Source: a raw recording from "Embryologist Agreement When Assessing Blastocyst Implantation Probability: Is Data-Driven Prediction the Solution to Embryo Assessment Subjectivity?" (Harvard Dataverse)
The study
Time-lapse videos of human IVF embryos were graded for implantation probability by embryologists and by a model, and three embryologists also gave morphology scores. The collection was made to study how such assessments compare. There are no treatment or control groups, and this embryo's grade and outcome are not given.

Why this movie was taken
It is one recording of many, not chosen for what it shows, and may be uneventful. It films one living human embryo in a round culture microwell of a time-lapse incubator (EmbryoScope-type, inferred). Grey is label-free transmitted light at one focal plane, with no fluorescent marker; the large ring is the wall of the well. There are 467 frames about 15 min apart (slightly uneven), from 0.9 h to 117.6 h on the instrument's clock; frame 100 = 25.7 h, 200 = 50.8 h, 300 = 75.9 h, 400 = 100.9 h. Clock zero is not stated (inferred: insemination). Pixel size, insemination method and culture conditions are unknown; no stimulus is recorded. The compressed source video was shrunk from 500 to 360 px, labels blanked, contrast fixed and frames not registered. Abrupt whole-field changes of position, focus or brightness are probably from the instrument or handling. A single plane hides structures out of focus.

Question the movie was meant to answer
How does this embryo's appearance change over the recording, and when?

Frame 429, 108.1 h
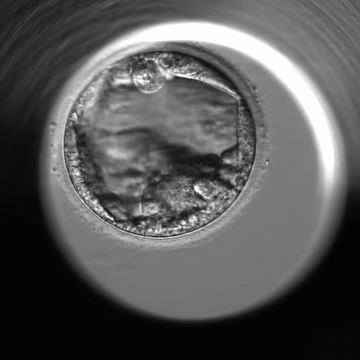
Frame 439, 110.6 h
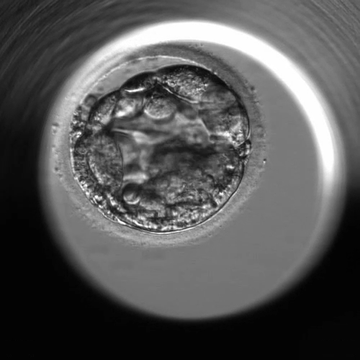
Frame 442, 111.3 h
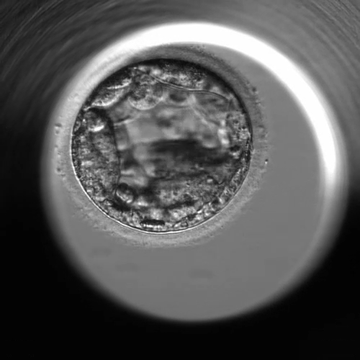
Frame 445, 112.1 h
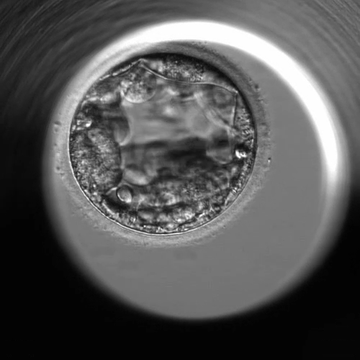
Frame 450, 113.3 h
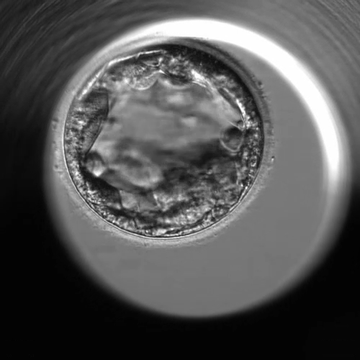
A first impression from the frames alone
Expansion stalls before the collapse, then passes the same size afterwards without stalling. Seen: diameter growth falls from about 4-5% per hour to only 2-3% in total between 108.1 and about 110.1 h, and collapse follows. After refilling, the embryo passes its former size near 113.3 h at about its earlier pace. Inference: the stall was therefore not a fixed size limit set by the zona. Either the wall was already leaking or contracting for up to two hours before it failed, or the first stretch softened the zona. A pre-collapse slowing could be an early sign of barrier failure. This is one collapse, and the diameters are approximate.

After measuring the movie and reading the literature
Blastocyst growth pauses an hour before collapse
One human blastocyst that had been swelling steadily stopped growing for about an hour, shrank slightly for half an hour, then suddenly collapsed, and about three hours later grew past the same size without stopping; similar pauses without collapse are common in the other embryos checked.

Tests that failed or could not be run come first. A growth pause does not by itself foretell collapse: in four recordings I counted 21 flat or turning stretches of an hour or more, and only two led to an abrupt collapse. Whether the cell layer leaked cannot be tested, because there is no tracer, pressure or ion signal.

A blastocyst swells because its outer cell layer pumps salt, and so water, into a sealed cavity, stretching the zona around it. Many human blastocysts suddenly deflate and refill. What happened just before this one did?

It swelled steadily from 104 h, at 7-8 px/h in diameter, with volume rising about 9-10% of the 192-px volume per hour. Growth stopped almost within one frame at 108.85 h and stayed at 192.1-192.2 px for one hour. It then shrank to 188.3 px in half an hour and by 110.6 h was 173.4 px, about 22% of its volume going in one interval. Particles on the zona show the same halt. The first reader was right in substance, but put the start 45 minutes early.

The embryo refilled at 7-9 px/h and passed 192 px at 113.3 h without pausing. In this one embryo an unchanging size ceiling set by the zona is therefore excluded; softening by the first stretch is not, although the zona recoiled enough to be filled again at 174-176 px.

Just before collapse part of the left wall thickens while the embryo slowly shrinks, which means net fluid loss for about half an hour before the wall detached. Whether fluid was leaking during the flat hour is inference.

The one other abrupt collapse, in OPHM_1488, also follows a flat stretch (2 of 2), with frame jitter, and growth there slows again at a similar size afterwards. LIDI_1272 pauses repeatedly and never collapses. None of five smaller drops follows a flat hour.

Could the imaging make this? A single plane could hide change in depth, and size is a cross-section turned into a sphere; compression and 15-minute sampling blur the exact onset and collapse. They do not readily make sectors and zona markers halt together with live, non-repeated frames. Left-side tracks are poor after frame 447, making later rates less certain.

The dataset record is silent on this and the source article was not found. The nearest opened paper, PMC11247853, already describes oscillating expansion, leak and pressure failure. New is only the fine time course before one collapse and the matched-size comparison. I rate it a clear example of known behaviour.

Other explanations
1. Ordinary pause of uneven expansion that happened to come before collapse (about 30%). For: 19 of 21 flat or turning episodes are not followed by abrupt collapse. Against: both abrupt collapses did follow one, and this one ends in slow shrinkage.
2. Temporary fall in ion pumping followed by barrier failure (about 15%). For: abrupt stop; transient trophectoderm sodium rise before one mouse collapse (PMC12043133). Against: no ion data here; full-rate filling soon afterwards.
3. Zona limits size, then is softened by the first stretch (about 8%). For: embryo fitted tightly in a thinning zona; softening untested. Against: volume rate did not fall gradually before 432; the zona recoiled, being refilled at about 174-176 px by frames 441-442. An unchanging zona limit alone is excluded in this embryo only; in OPHM_1488 growth slows again at 210-212 px (2 px/h, frames 461-466), so there it is not excluded.
4. Focus, stage or tracking artefact (about 2%). Against: sectors and zona markers agree; background steady.

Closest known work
Nearest opened: PMC11247853 (passages read). AI-measured human collapses; says blastocysts expand with oscillations, that rounding of dividing cells can cause focal leakage (citing Huang 2016, not available to me), that collapse may be acute failure under rising pressure, and that most re-expand within 3 h. Same: collapse, leak idea, recovery time. Left as new: only the 15-min size course of the last 1.5 h before one collapse and the comparison at matched size afterwards.
PMC12043133 (passages read): mouse; one embryo shows a transient trophectoderm sodium rise just before collapse, and pump inhibition beforehand is proposed. Same: a forerunner. Differs: ion signal, mouse.
PMC8933899 (passages read): hourly human blastocoel area; expansion rate defined to be independent of collapses.
PMC6993169 (passages read): collapse and outcome; no pre-collapse rate in passages read.
PMC6334947 (passages read): area just before and at the minimum of contraction; end points only.
PMC11595650 (passages read): AI area and zona thinning over 5 h; no pre-collapse analysis in passages read.
PMC10546075 (passages read): meta-analysis; mechanisms of collapse remain unclear.
PMC6993166 (not opened): contraction and ploidy, abstract opening only.

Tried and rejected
A pause as a specific warning of collapse: came out against, 2 of 21 episodes. A pause before every contraction: rejected, 0 of 5 smaller drops. Gradual approach to a maximum: rejected, volume rate is steady until frame 432. A fixed size limit: rejected for this embryo only. Repeated frames and focus or drift: rejected. Zona recoil from particles just after collapse: not usable, left particle lost in 439-443. Not run: leak, pressure or ion tests (impossible here); the other 139 recordings (not available).

